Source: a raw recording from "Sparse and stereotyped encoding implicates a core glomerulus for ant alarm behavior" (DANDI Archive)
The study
The authors image odour-evoked calcium responses in the antennal lobe, the brain's first smell centre, of living clonal raider ants (Ooceraea biroi). They give alarm pheromones, general odorants or paraffin oil (negative control), to ask how alarm pheromones are represented across glomeruli and how alike this is between individuals.

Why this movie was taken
It is one trial of many, from the unilateral alarm pheromone set; nobody chose it for what it shows, and it may be uneventful. A worker 92-99 days into adulthood got 48% 4-methyl-3-hexanol, an alarm pheromone, from 2.3 to 7.3 s. GCaMP6s in olfactory sensory neuron axons brightens as calcium rises. Right antennal lobe; up is lateral, right is anterior (the picture may be rotated or mirrored). Two-photon, 0.83 volumes/s, 40 frames, 0 to 47.18 s, 0.385 µm per pixel. Left: fluorescence, dim planes brightened. Right: largest dF/F among planes against the first two volumes, black 0% or less, white +150%; falls are not shown. Both project 8 of 33 planes (35-140 µm deep, 15 µm apart), so depth is lost and structures between planes are missed. Sideways shifts were corrected; depth drift and bleaching were not, and movement can cause speckle or bright edges at right.

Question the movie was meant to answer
Does fluorescence in the antennal lobe change around the odour pulse, and if so where, when and for how long?

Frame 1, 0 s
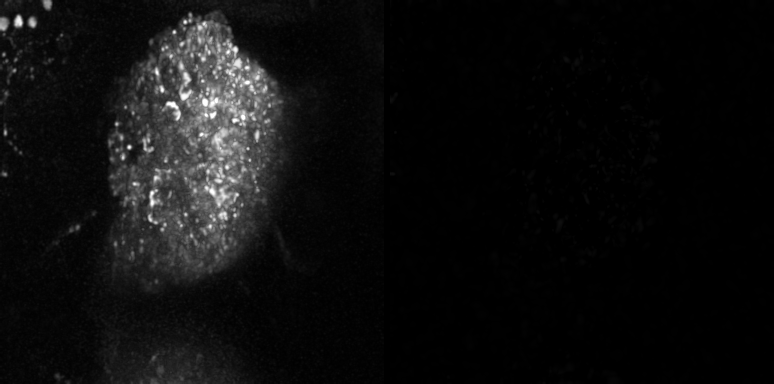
The antennal lobe is at rest, about two seconds before the alarm pheromone arrives. Olfactory sensory neurons in the antenna send their axons here and sort them into glomeruli, synaptic knots that, in insects generally, each gather axons sharing a receptor type. Clonal raider ants have about 500, reflecting their expanded odorant receptor family. Odorant binding makes these neurons fire, calcium enters their terminals, and GCaMP6s brightens; the terminals then drive projection neurons and local interneurons, which are not the labelled population of interest.

The labelled axons fill the lobe as a dense oval neuropil. Bright puncta are probably axon bundles and varicosities, and curved bright rims around dimmer centres suggest terminals crowded at glomerular edges, though stacked planes blur most boundaries. This brightness reflects sensor content and axon density as well as resting calcium, so a bright spot need not be active. Rounded bodies and beaded fibres beyond the lobe's posterior-lateral edge may be other GCaMP-expressing cells. The dF/F map is nearly blank, as expected because this volume helps define the baseline.

The pulse of 4-methyl-3-hexanol will test whether an alarm signal recruits a few glomeruli or many, and how long their calcium stays raised.

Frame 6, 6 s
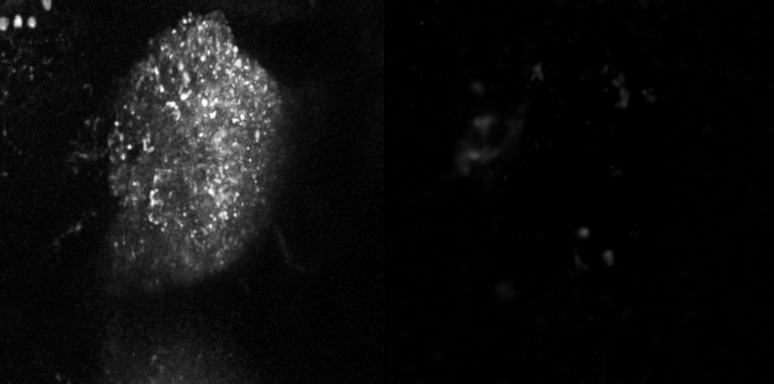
Little in the antennal lobe can yet be credited to the alarm pheromone. Two compact spots, about 4 to 6 µm wide, brighten in the medial neuropil. One is already at its full +45% by 2.4 s, barely after nominal onset, the other builds until about 5 s, and both persist at 6 s. Published recordings from this preparation take the first five volumes as baseline because responses typically begin later (PMC11265976), so these spots are probably spontaneous activity in a few terminals, or varicosities moving into the plane. Most bright resting puncta barely change, confirming that resting brightness does not mark activity.

The largest change is a branched patch of fibres just outside the posterior margin. The fibres begin to brighten by 1.2 s, before the odour, and rise several-fold by 2.4 s, while beaded fibres farther posterior-lateral lose about half their brightness by 6 s. Opposite changes in neighbouring structures, starting before the stimulus, fit tissue shifting in depth better than calcium.

At 6 s, faint patches appear in the lateral-anterior and lateral-posterior neuropil, reaching only about +20%. They may be the first odour-driven calcium, almost four seconds after nominal onset, though movement could also produce signals this weak.

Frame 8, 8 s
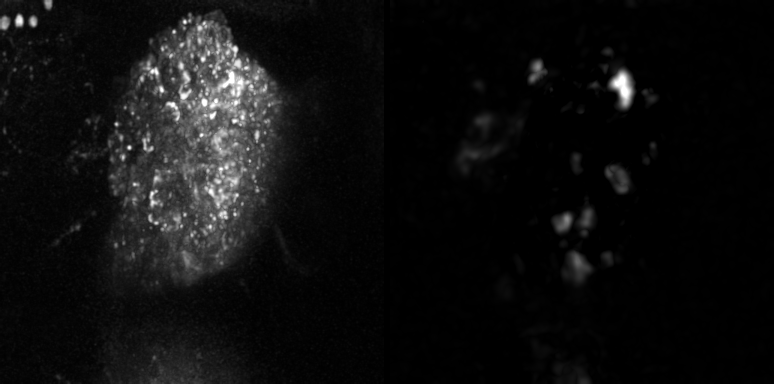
The alarm pheromone is now driving a strong response in a sparse, scattered set of glomeruli. An elongated lateral-anterior region, about 10 by 17 µm, rises from faint at 6 s to +150% or more at 8 s, and its axons become visibly brighter in the raw fluorescence.

A medial region and an oval brighten by 7 s. Two compact regions between them stand out by 8 s, and a small lateral-posterior pair strengthens. The oval lights up as bands around a dimmer strip, which could mean terminals concentrated in a glomerular shell, though overlapping planes could look the same. Most of the lobe shows no rise, so a general shift in depth is unlikely to explain these changes.

The rise comes more than three seconds after nominal onset and continues past 7.3 s, probably reflecting delayed odour arrival and clearance plus GCaMP6s summation. The early medial spots dim only a little and do not follow this rise, and the posterior patch barely changes, so neither looks odour-locked.

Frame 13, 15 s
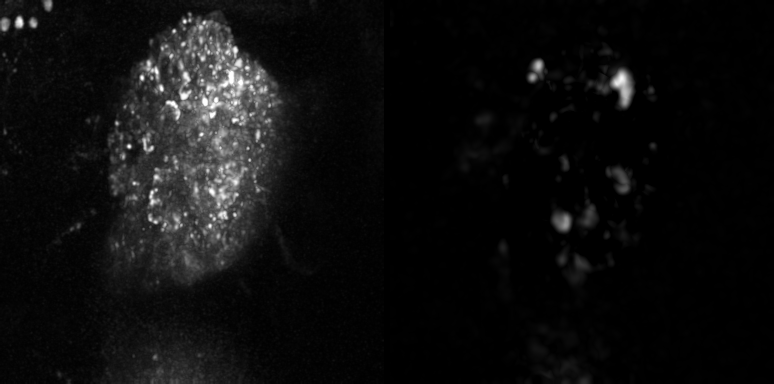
The alarm-activated glomeruli reach their peak after the pulse, then begin to decline at different rates, though all are still raised almost eight seconds after it ended. The lateral-anterior region stays at or above +150%, the top of the scale, from 8 s to 13 s, spreads widest at about 11 s and is only modestly reduced at 15 s. The more posterior of the two compact regions strengthens until about 11 s and has lost roughly a third of its rise by 15 s, whereas the oval holds until 13 s before its outer band weakens. The medial region falls fastest, by more than half, and the small lateral-posterior pair stays bright.

GCaMP6s usually decays faster than this, so sensory terminals are probably still receiving calcium, perhaps through lingering pheromone or prolonged firing. The unequal declines suggest receptor-specific sensitivity or adaptation, though local inhibition or depth drift could contribute. The responding set remains sparse.

A thin curved band appears at 10 s along an already bright rim, then weakens, so movement may explain it. The posterior patch fades with its fibres, as expected if the tissue is returning toward its original depth; the two early medial spots fade too.

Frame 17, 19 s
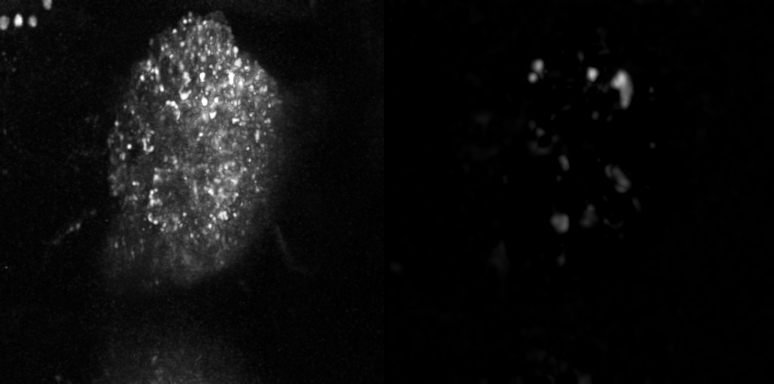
The alarm response is subsiding slowly, while one additional site brightens long after the pulse. The lateral-anterior glomerular region and the small lateral-posterior pair dim only modestly, whereas the more posterior compact region loses about half its remaining signal and the medial region has nearly disappeared by 19 s. The oval stays weakly raised in the same place, now mostly along an inner band rather than its rim. Sensory terminals therefore still hold raised calcium almost 12 s after the pulse, probably through lingering pheromone or continued firing, with recovery differing between glomeruli.

Between the two lateral responders, a spot about 5 µm wide emerges at 16-17 s and strengthens through 19 s, with a matching punctum brightening in the raw fluorescence. Its neighbours are declining, so it may be spontaneous firing, a delayed response or release from inhibition. A bright varicosity drifting into the plane is also possible. A faint arc strengthening along an already bright posterior rim is more probably movement.

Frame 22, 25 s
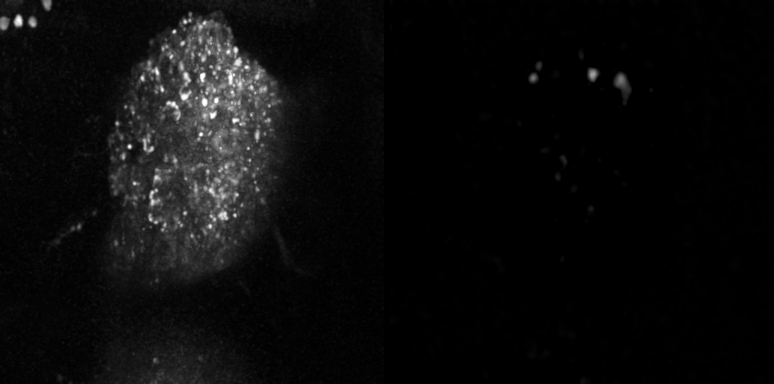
The alarm response is contracting to a few lateral sites as calcium clears from most of the other responding terminals. The medial region has already faded, and the two compact central regions continue the decline that began at about 11 s; with the oval, they drop sharply between 21 and 22 s and are almost gone at 25 s. The lateral-anterior region dims gradually but is still clearly raised almost 18 s after the pulse. In the small lateral-posterior pair, the originally brighter member falls below its partner, so the two may be separate glomeruli with different recovery.

Gradual lateral decay fits calcium clearance as firing or lingering pheromone wanes. The shared drop is less easily explained by receptor-specific recovery: unresponsive neuropil dims in the same volume, and the oval's inner band partly rebounds at 24 s before vanishing. A small depth shift therefore probably adds to real decay. Bleaching probably adds too, since unresponsive neuropil has lost about a quarter of its starting fluorescence.

The late lateral spot barely declines and becomes the strongest site by 23 s, making one brief spontaneous burst unlikely; prolonged firing or a displaced varicosity remains possible.

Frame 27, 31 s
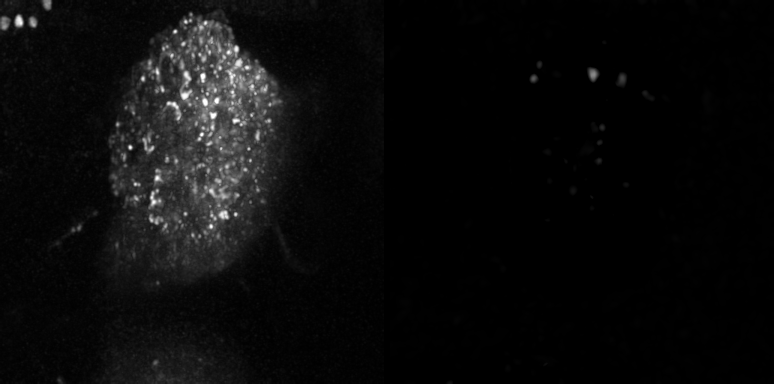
The alarm response is waning, with visibly raised calcium now confined to a few small lateral sites. The lateral-anterior region loses its medial extension and shrinks to a dim compact remnant by 31 s, about 24 s after the pulse. Its gradual fading over this interval fits falling receptor drive and calcium removal from the terminals, but the map overstates how complete this is: unresponsive neuropil has lost about a quarter of its starting fluorescence, probably by bleaching, and against that neuropil the region is still raised by nearly half. The small lateral-posterior pair also weakens, flickering between volumes.

The late lateral spot remains the strongest and loses only about 15% of its rise. Having outlasted its neighbours, it no longer follows the odour's time course, so a displaced bright varicosity or independent sustained activity seems more likely than a delayed odour response.

From 28-29 s, several tiny central spots appear while others vanish. Bright puncta sharpen in the raw fluorescence nearby, and a faint rounded outline blurs at the same time, so the tissue probably shifted in depth. The faint strip at the anterior edge is probably movement too. Neither suggests newly recruited glomeruli.

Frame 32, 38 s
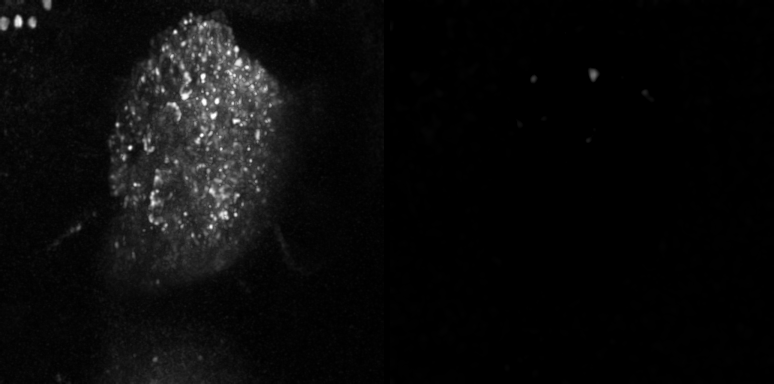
The main alarm response now falls below its starting level of fluorescence. The lateral-anterior glomerular region, the strongest alarm responder, dims at 33 s, is barely detectable at 34 s and cannot be seen on the map from 35 s, about 28 s after the pulse. Its sensory terminals have probably lost most of their odour-driven calcium. A small excess may remain, because the unresponsive neuropil has by now dimmed by about 30%, probably through bleaching, and the region is still roughly 15-20% brighter relative to it.

One member of the small lateral-posterior pair vanishes by 36 s, while the other is only weakly raised at 38 s. This different timing still fits two separate glomeruli, but the signals are now small.

The late lateral spot hardly changes, further separating it from the odour response. The tiny central spots mostly vanish together between 35 and 36 s, while a fibre outside the lobe also becomes fainter. This supports a depth shift rather than newly recruited glomeruli.

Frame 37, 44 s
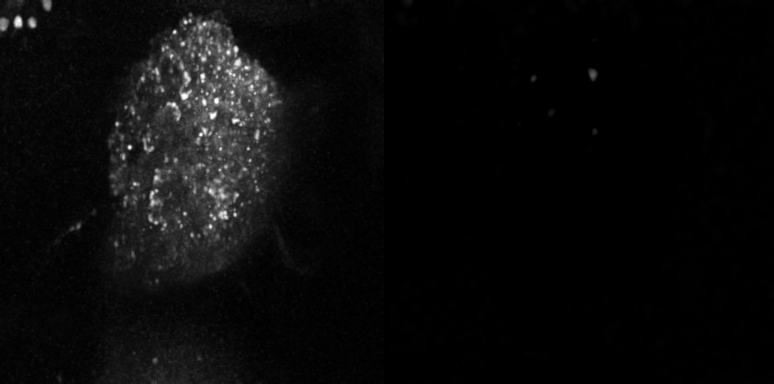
The antennal lobe stays quiet, and no alarm-responsive glomerulus is recruited again. The lateral-anterior glomerular region remains undetectable on the map through 44 s, almost 37 s after the pulse, so its disappearance looks like a lasting end to the response rather than a brief dip. Relative to the dimming unresponsive neuropil it is now raised by only about a tenth, too little to separate from uneven bleaching. One member of the lateral-posterior pair persists weakly, either as slow recovery or as a slightly displaced varicosity.

The late lateral spot is still the strongest but loses about a fifth of its rise. Its slow dimming since 19 s broadly follows the fading of the whole lobe, as expected of a bright structure that has moved into the plane and holds steady calcium. A small central spot beside a cluster of bright puncta strengthens at 39-41 s, then weakens, while a more posterior one is clear at 39 s and gone by 44 s. Another faint spot appears at 44 s next to an already bright curved rim. These sites are tiny and scattered, so slight tissue movement or spontaneous axon firing is likelier than a delayed alarm response.

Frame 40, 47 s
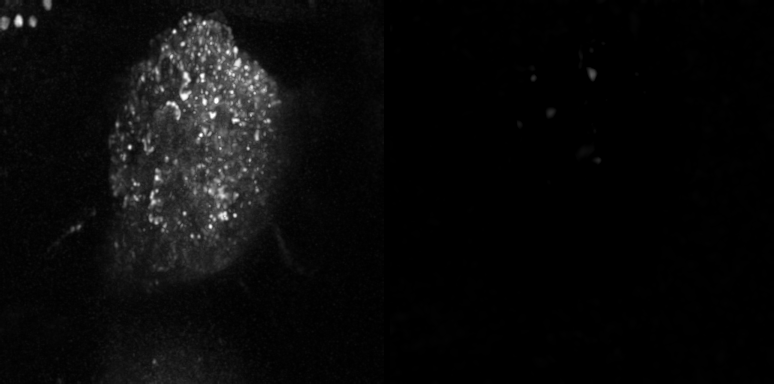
The antennal lobe ends the trial without renewed recruitment of its main alarm responders. The lateral-anterior glomerular region stays undetectable almost 40 s after the pulse, apart from isolated specks along the lateral edge. One member of the lateral-posterior pair remains faintly raised, and the late lateral spot remains the strongest, again unlike an odour-locked response. Unresponsive neuropil is now about a third dimmer than at the start, so rest here means no rise above the opening level rather than proven resting calcium.

The faint spot beside the curved rim strengthens at 45 s and is weaker but still clear at 47 s. Meanwhile the central spot fades, and a dim patch with a neighbouring spot appears more medially from 46 s. Fine texture in the labelled axons changes at the same time, so slight tissue movement is the likeliest cause, though spontaneous axon firing remains possible.

Overall, this trial is consistent with 4-methyl-3-hexanol evoking a sparse response that builds over seconds and outlasts the pulse by at least 27 s. In fruit flies, too, sensory axons can hold calcium after an odour ends (PMC5960692). One trial cannot separate lingering pheromone from prolonged firing, nor show that the pattern repeats.

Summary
In the antennal lobe, olfactory sensory neuron axons end in glomeruli, probably sorted by receptor type as in other insects. Odour-driven firing brings calcium into their terminals, which GCaMP6s reports. The lobe began at rest (0 s). The alarm pheromone was given nominally from 2.3 s. Two small medial spots brightened at 2-5 s and faded by about 17 s, and a posterior patch began to rise before the odour; neither looks odour-locked. Between 6 and 8 s, a sparse set of sites rose together: a lateral-anterior region to +150% or more, an oval, two compact central regions, a medial region and a small lateral-posterior pair. Most of the lobe showed no rise. Several sites strengthened until about 11 s, after the pulse ended at 7.3 s. The medial region faded by 19 s, and the central responders, already declining, dropped sharply at 21-22 s, probably partly through a depth shift. The lateral-anterior region faded gradually and was undetectable on the map from 35 s. By 47 s only small scattered spots remained.

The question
Yes: fluorescence rose in a small, scattered set of lateral-anterior, central, medial and lateral-posterior sites, probably glomeruli. The main rise came at 6-8 s, late in the pulse, and most sites peaked at 10-11 s. Central and medial signals were nearly gone by 25 s; the lateral-anterior one lasted to at least 34 s. The contrast between 0, 8, 25 and 38 s shows this best. The movie answers partly: location and onset are fairly clear, but skipped planes and the projection prevent a glomerulus count, and decreases are hidden. Unresponsive neuropil dimmed by about a third, probably through bleaching, so response endings are minimum estimates. A repeat of this odour in the same ant raised the same main sites at 6-8 s, but not the early spots, the posterior patch or the late lateral spot. A 4-methyl-3-heptanone trial raised the lateral-posterior site but gave no comparable lateral-anterior response. The lateral-anterior region might thus be the alcohol-selective glomerulus PG_a, which does not respond to 4-methyl-3-heptanone (PMC11265976); that identity is a guess. Attribution to the pheromone is likely, though this ant's paraffin oil trial was not compared.

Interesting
1. The central oval lit up as bands around a dimmer strip (8 s), and an inner band outlasted the rim. Terminals may occupy part of a glomerulus, or overlapping planes may mix two glomeruli. My confidence in a true shell is low. Dense-plane imaging with synaptic and projection neuron labelling would test it.

2. Calcium outlasted the pulse by at least 27 s and declined unevenly. Lingering pheromone, prolonged firing or slow clearance could explain this. I am fairly sure of persistence, less sure that recovery is glomerulus-specific. Recording airborne odour with a photoionisation detector alongside antennal spiking, plus repeated trials with drift correction, would separate these.

3. A lateral spot appeared at 16-17 s, between fading responders, and was still present at 47 s at about half its peak rise; relative to the fading neuropil it hardly dimmed. It could be sustained independent activity, release from inhibition or, perhaps most likely, a displaced varicosity. My confidence in a biological response is low. A calcium-insensitive red marker in the same axons would expose displacement; paraffin oil trials would test odour dependence.

